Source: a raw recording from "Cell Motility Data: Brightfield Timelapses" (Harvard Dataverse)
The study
The authors embed human lung fibroblasts (CCL-151) in light-crosslinked PEG-peptide hydrogels carrying the RGDS adhesion peptide, with 0 or 10 mM of a self-assembling collagen-mimetic peptide linker (CMP1a), and test how the matrix affects cell motility. Cell type, gel make-up and culture details are inferred from the paper; the files give only day and peptide dose.

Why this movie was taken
It is one recording of a set of three gels per condition and two fields per gel, made to measure motility. This is the 10 mM CMP1a condition, gel 2, field 1, at 37 C and 5% CO2. Grey is transmitted light (laser-scanned brightfield, 10x/0.3), with no fluorescent marker. There are 25 frames, 30 min apart, over 12 h (about 24 to 36 h after encapsulation); the field is 639 µm wide (1.248 µm per pixel). No stimulus is recorded. Each frame is one fixed focal plane from a z-stack, so cells above or below it are blurred. Drift is uncorrected: the field shifts by an estimated net 120 µm right and 30 µm up, in steps of up to about 35 µm. Focus and background brightness can also change. Motion shared by all objects is not migration.

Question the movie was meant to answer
Do fibroblasts in the 10 mM CMP1a gel move or change shape relative to their surroundings over these 12 h, and how?

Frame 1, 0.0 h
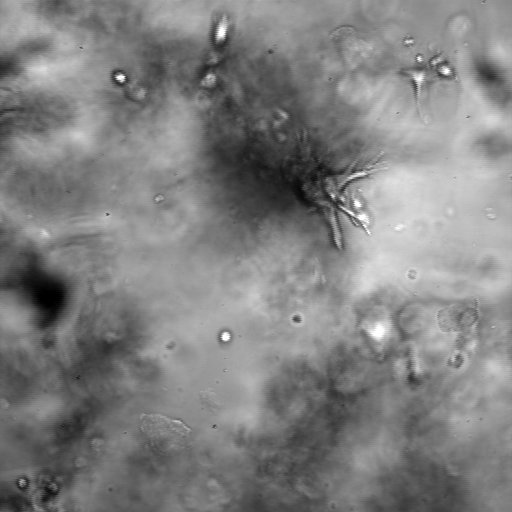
Human lung fibroblasts sit inside a PEG-peptide hydrogel, about a day after encapsulation. Their integrins can bind its RGDS peptides, letting actin polymerisation push protrusions outward while actomyosin pulls on the anchored ends. In a covalent mesh finer than the cell, advance usually also requires proteases to cut the crosslinks (PMC3857815), or an existing gap or soft path. CMP1a adds self-assembling, collagen-like linkers, which could supply fibrous structure or alter local mechanics; the movie tests whether cells in this matrix extend, retract or translocate relative to their neighbours.

The cells are already in mixed states. Near the centre, a dense group, probably several fibroblasts, sends out straight, tapering processes tens of micrometres long, several of them fanning to one side, so adhesion and matrix penetration have probably begun there. A separate cell near the upper edge has a compact body, short arms and one long, thin process, a polarised shape, though one frame cannot tell its front from its rear. Elsewhere, compact, refractile bodies without visible processes may be unspread or dying cells. The cloudy texture probably reflects uneven gel and out-of-focus material; without a label, it cannot be assigned to CMP1a assemblies. One frame shows spreading but not motility, and processes outside this plane are missed.

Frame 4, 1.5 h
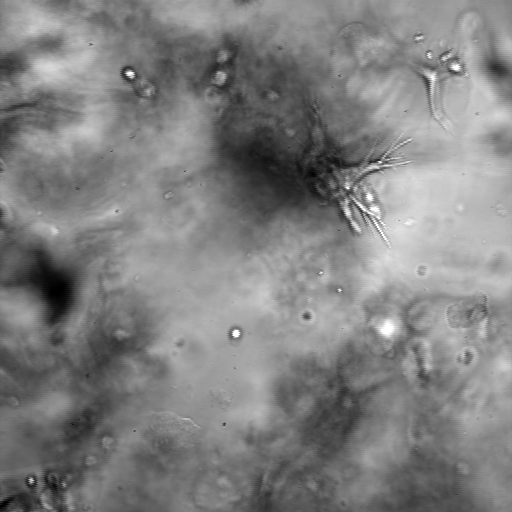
The central fibroblast group is remodelling its processes while its core shifts only about 5-10 µm through the gel. After subtracting the shared drift (about 13 µm right and 4 µm up, judged from the isolated round bodies), processes on the right side lengthen by roughly 20-25 µm and divide into finer branches, and a thin lower process gains a similar length, while its stouter neighbour shortens by about 15-20 µm. On the opposite flank an upper process advances roughly 35 µm in steady steps, though it lies in the dark, slightly blurred part of the group and better focus may exaggerate this. Actin-driven extension at some tips, with weakened adhesion and actomyosin pull at others, would explain the mixture.

The cell near the upper edge lengthens its thin process by about 25 µm, with a bend near the tip, while its body stays put, so this end behaves as a growing protrusion. Its gradual advance argues against a simple focus change, and proteolysis or a soft path could both permit it.

Near the top, a bright elongated body moves out of the field within about 1 h, faster than drift. It may be a migrating cell or loosely held material.

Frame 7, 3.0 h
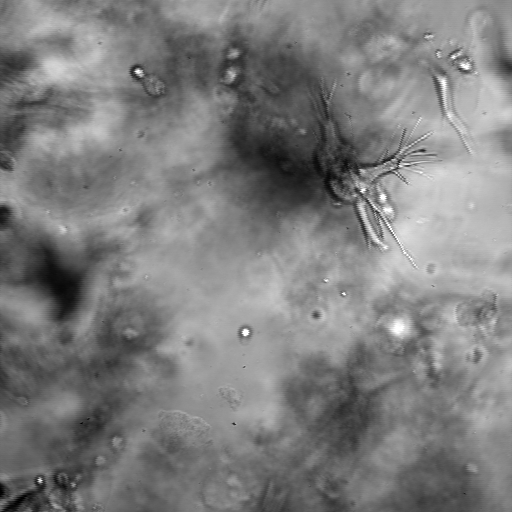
The central fibroblast group has shifted into net outgrowth, with its processes advancing in several directions at once. After removing about 12 µm of shared drift, the long, thin lower process advances roughly 35 µm in small steady steps, so actin assembly at its tip is probably outrunning retraction. The stouter neighbouring process also lengthens and its end bends sideways, so the shortening on this side at 1.5 h did not persist. The right-hand fan reaches about 25 µm further and splits into more thin branches, while an upward process now shows a forked tip, though focus may add to that. The core moves only a few micrometres, so this is spreading more than translocation.

The separate upper cell extends its protrusion another 30 µm or so while the short arms at its opposite end narrow and fade. That may be early rear retraction, or arms leaving the focal plane. Nearby isolated round bodies stay unspread, so the growth is local to these cells; protease cutting or soft gel paths could each permit it.

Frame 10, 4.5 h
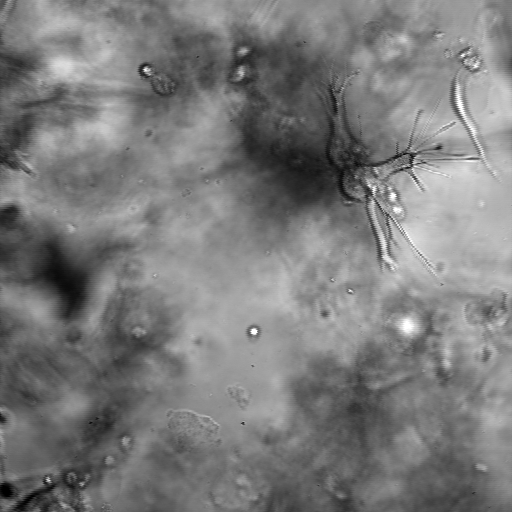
The separate upper fibroblast now looks as if it is passing from spreading into migration. Beyond the shared drift (about 10 µm right), its protrusion tip advances roughly 40 µm, and the thick cell body follows by about 20-30 µm, leaving a narrow tapered rear. This strengthens the retraction reading of its fading arms, although tilt in depth could contribute. Front adhesions probably hold while actomyosin pulls the body into the path already opened.

The central group mainly keeps extending, as its core shifts only about 4 µm. Both lower processes gain about 25-30 µm and fork at their ends. The thin one then resolves back to a single tip; in the stouter one the outer arm becomes dominant while the inner arm thins but remains. Branches may be probing the gel, with the better-anchored one favoured. In the right-hand fan, fine branches lengthen by up to about 40 µm while their hub advances little more than the core, and by 4.5 h the longest reaches the migrating cell's outline; contact and crossing at another depth look alike here. The upper process stays forked, making focus alone an unlikely explanation for that fork.

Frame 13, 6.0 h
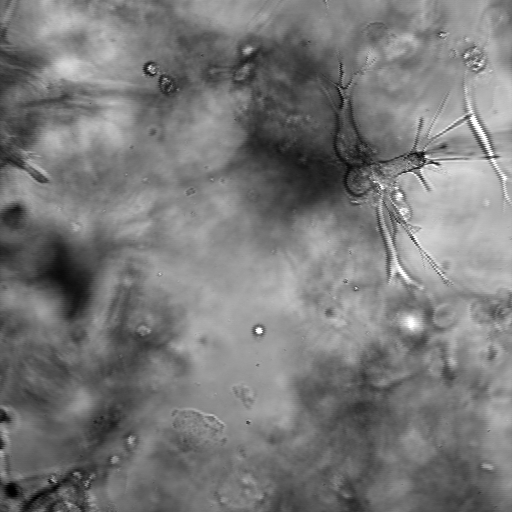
The separate upper fibroblast is now migrating by pulling its body into the path its protrusion opened. With about 6 µm of shared drift removed, its thick body advances roughly 40 µm, more than the visible gain at the leading tip (about 25 µm), and leaves a thin trailing thread. Actomyosin is probably driving contents forward while a few rear adhesions still hold. The tip has reached the field edge, so its advance may be underestimated.

The central group's core still barely moves while it redistributes growth. Both arms of the upper fork lengthen by about 20-25 µm. The stouter lower process gains some 40 µm and its two arms separate clearly. Its thin neighbour nearly stalls at the tip, while a swelling appears along its shaft, possibly cell contents entering it. In the right-hand fan the trunk widens and one branch shortens. Two other branches reach the migrating cell's outline, and one already continues about 10 µm beyond it. A branch stopped by stable contact would not do that, so this one probably crosses at another depth.

At the left edge, another cell's process advances about 15 µm, so outgrowth is not confined to one spot.

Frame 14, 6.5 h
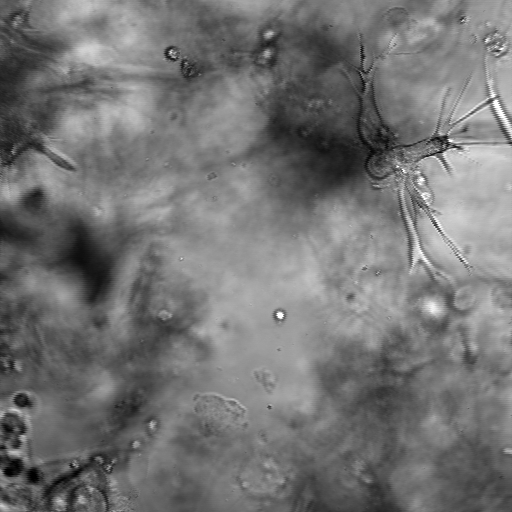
Most of the apparent motion here is the gel shifting as a whole: isolated round bodies and the central cells' core move together by about 27 µm right and 20 µm up. With that removed, the core is stationary and the central group continues to grow at selected tips, so adhesions probably hold it in place while actin assembly extends its edges.

In the upper fork, growth is confined to one arm: it gains roughly 10 µm and also sends out a fine side branch at least 30 µm long, while the other arm hardly changes. The side branch is probably a new probe into the gel, though a tilted branch coming into focus could look similar, and its appearance within half an hour makes that a real alternative. One short branch of the right-hand fan lengthens by 15-20 µm. The stouter lower process still creeps forward, and its thin neighbour gains about 7 µm, so its tip is moving again. The process at the left edge advances about 8 µm.

One fan branch now pokes just past the migrating cell's outline, leaving contact possible but unproven. That cell's front has drifted out of view, so its migration can no longer be measured fully. Cells at the lower left came into view with the shift.

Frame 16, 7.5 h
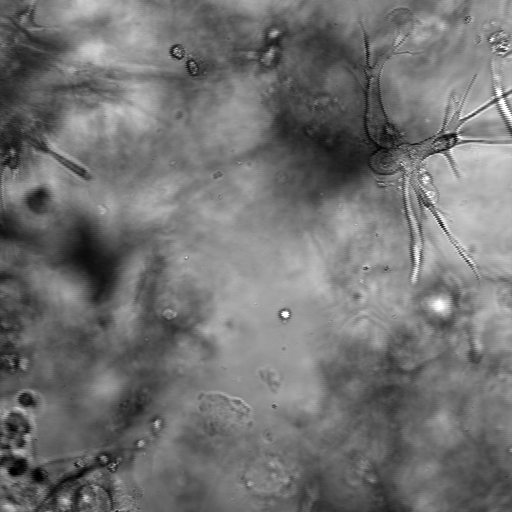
The central fibroblasts are now pruning branches while keeping others, a cycle of probing and retraction around a core that still holds its place. The stouter lower process keeps both arms at 7.0 h, then loses its outer arm, some 40 µm long, within the next half hour. The remaining arm has gained about 15 µm. Failed adhesions followed by actomyosin contraction would explain such a fast loss; a tilt out of focus is less likely because neighbouring structures stay sharp. A faint streak stays along the lost arm's course, perhaps a retraction fibre or the track it opened in the gel.

Its thin neighbour keeps growing (about 15 µm beyond roughly 7 µm of shared drift), and its root is now thick and dark. In the upper fork, one arm gains about 15 µm while the fine side probe on the other shortens by about 20 µm.

A fan branch extends across the migrating cell to the field edge, at least several micrometres further than before. It does not stop there, which favours crossing at another depth over stable contact.

The left-edge process advances steadily, by about 17 µm, so outgrowth continues elsewhere too.

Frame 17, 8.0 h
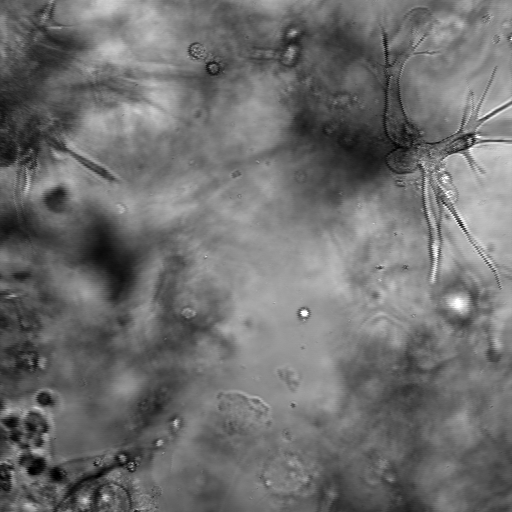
The central fibroblasts keep their core anchored and grow at only a few tips, and most of the motion in this interval is the gel itself shifting about 24 µm right. With that removed, the core moves by no more than a couple of micrometres. The lower process nearest the fan advances about 7 µm, while the other lower process barely moves. One fan branch gains 7-9 µm, and a short lower branch swings outward by about 10 µm. The upper fork keeps its side probe, and one arm may shorten by about 5 µm, too little to separate from a tilt in focus. Such uneven behaviour suggests each tip's local balance of actin assembly, adhesion and matrix resistance sets its growth.

The process at the left edge gains another 11 µm or so, and its blunt end looks more pointed, probably a narrow leading protrusion. The migrating cell has left view largely by drift, so its disappearance says nothing about its speed.

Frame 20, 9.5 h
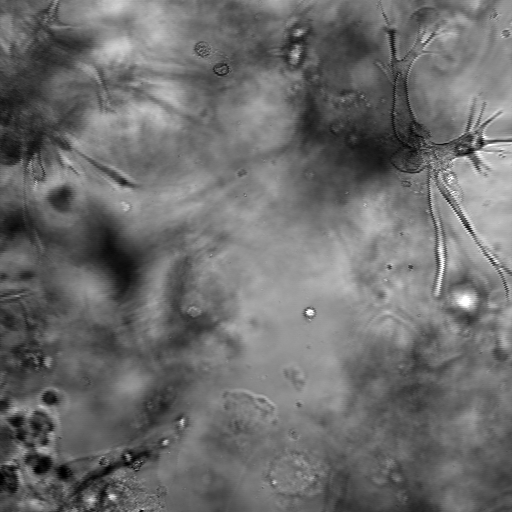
The central fibroblasts are reallocating their processes: the fan gives up long branches, keeping one that still runs to the field edge, while other tips advance and the core stays anchored, moving only with the shared drift (about 7 µm right). A thin fan branch some 70 µm long is gone within half an hour. The thicker oblique branch that reached the field edge persists until 9.0 h, then ends inside the field at 9.5 h. Such abrupt losses suggest adhesions letting go under actomyosin pull, although focus shifts slightly here. The retreat also argues against a lasting attachment to the migrating cell. By 9.5 h a new short branch stands on the same trunk.

The two lower processes extend about 18 and 14 µm, and the one nearer the fan bears a side branch behind its tip. Its thick root also spreads into the shaft, so cell contents are probably moving outward along it. One upper arm sends a thin tip about 25-30 µm further.

Elsewhere, the left-edge process gains about 20 µm, its swollen part following the narrow tip, perhaps cell contents being drawn forward. A compact cell near the top steadily loses about 20 µm of its side arm, probably retracting it.

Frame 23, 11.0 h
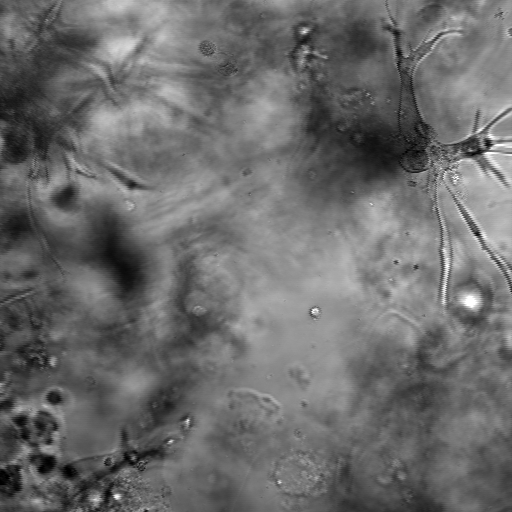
The fibroblasts are still exchanging weak branches for a few dominant ones, and the central core again moves only with the shared drift (about 7 µm right). In the upper fork, one arm loses its spray of fine branches, including the side probe, and ends as a single bent arm reaching about 20 µm further, while the other arm's end thickens and splits into short tips. Selective anchoring with actomyosin retraction of the rest would fit. The fan's lower branch lengthens by about 25 µm, and the oblique branch that had retreated reaches the field edge again by 10.0 h. The inner lower process gains about 15 µm. The outer one narrows at its root while its swollen middle moves about 10 µm outward, as if its contents were leaving the group.

The left group is also active. A long thin process advances about 30 µm, mostly in the first hour, then nearly stalls. Its thicker neighbour extends its tip by 10-15 µm, but its swollen part moves only about 5 µm and the stretch behind it thins, probably as contents shift forward, or by tilting in depth. Beside them a branched cell sends out a new, blurred arm, growing along or into this plane.

The compact cell near the top now shows short arms on its opposite side, so its earlier retraction was probably part of reshaping; defocus may contribute.

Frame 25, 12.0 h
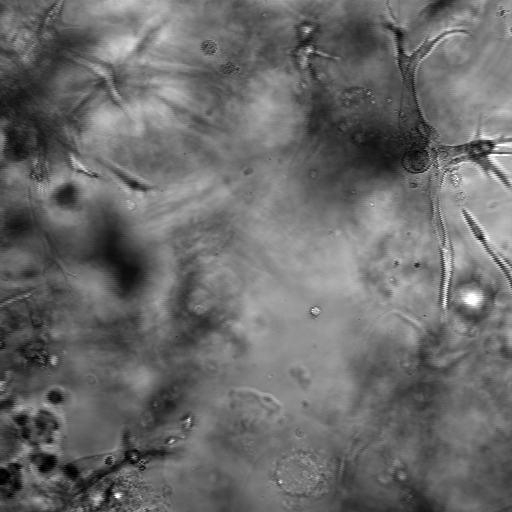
The outer lower extension detaches from the central group, so it may be a separate elongated fibroblast rather than a process, contrary to my earlier notes. Its attached end barely moves until 11.5 h, then pulls back roughly 30 µm in half an hour and leaves a pointed rear, while its swollen middle, possibly the nuclear region, advances only about 4 µm. Rear adhesions or a cell-cell link probably gave way under actomyosin tension; dermal fibroblasts in another PEG gel also elongate, attach, move the body and then release the rear (PMC3857815). Shed cytoplasm or a link tilting out of focus remain possible, and its front lies outside the field.

Shared drift is only 1-2 µm, and the round core stays put. The fan loses its oblique upper branch by 11.5 h, and a short upright one lengthens, then shrinks or fades. Elsewhere, the bent upper arm gains about 7 µm, the thin left process about 12 µm and the compact top cell's side arm about 15 µm. The left branched cell's blurred arm also lengthens.

Over 12 h, these cells mostly reshaped around anchored bodies, with one clear migration and now a possible departure. CMP1a's contribution needs the 0 mM gels.

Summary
Fibroblasts in this gel probably advance by a cycle: actin pushes thin protrusions into the matrix, integrins anchor some of them on RGDS, and actomyosin pulls in the rest or draws the body forward. Proteolysis or soft paths could open the way; the movie shows none of these molecules. From 0 to 6 h, the central group changes from a compact fan to long, branched processes while its core creeps about 10-20 µm relative to the gel, then stops. The separate upper cell extends first (0-3 h), then pulls its body after the tip (3-6 h), about 40 µm in the last 1.5 h, before drift takes it out of view. From 7 h, the central group prunes branches, losing lengths of 40-70 µm within half an hour, yet keeps a few dominant ones: the inner lower process gains roughly 100 µm over 12 h. Left-hand cells also extend. By 12.0 h, an elongated outer piece, whose shaft had been thickening since about 6 h, separates from the group, probably as a distinct cell.

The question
Partly answered. Fibroblasts clearly change shape relative to their surroundings: comparing 0, 4.5 and 9.5 h shows long processes growing, branching and being lost around a core that, after its early creep, follows the shared drift (about 115 µm right and 25-30 µm up over the whole movie). Whole-cell movement is less common. The upper cell gives the clearest case, at 3.0-6.0 h; the separation at 11.5-12.0 h is a possible second, since its front is out of view and its swollen middle advances only about 4 µm. Many round bodies never spread. One focal plane, drift and field exits prevent a motile fraction or reliable speeds. One 10 mM gel cannot show what CMP1a contributes, and outgrowth from clusters and cell detachment are also seen in 0 mM recordings.

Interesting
1. The outer lower extension holds its link to the group until 11.5 h, then recoils about 30 µm. This could be a cell leaving a cluster once its rear adhesions or cell-cell link fail. In a 0 mM gel, a process likewise lengthens from a cluster for hours, then frees its rear at 10-10.5 h and becomes a separate elongated cell, so the behaviour does not require CMP1a. Moderately sure of the separation, less of the cause. Membrane and nuclear labels in z-stacks would show whether it is a whole cell; myosin inhibition should delay release.

2. Thick cell regions follow thin tips, in the upper cell (3-6 h), the left process (by 9.5 h) and the outer lower extension, whose swelling appears by 6 h and moves outward before the rear lets go. The nucleus may limit passage through a narrow path that the tip enters easily; moving it is considered a critical step in 3D matrices (PMC6158345). This is tentative, because nuclei are not identified. Nuclear labelling with protease or myosin inhibitors would test it.

3. Outgrowth is most vigorous around dense groups, while several isolated round bodies stay unspread. Neighbours may share matrix degradation, or the round bodies may be dying cells or not cells at all. Low confidence: the same pattern appears in 0 mM fields, but none was counted. Viability dyes, a cleavable-peptide reporter and varied cell density would separate these.

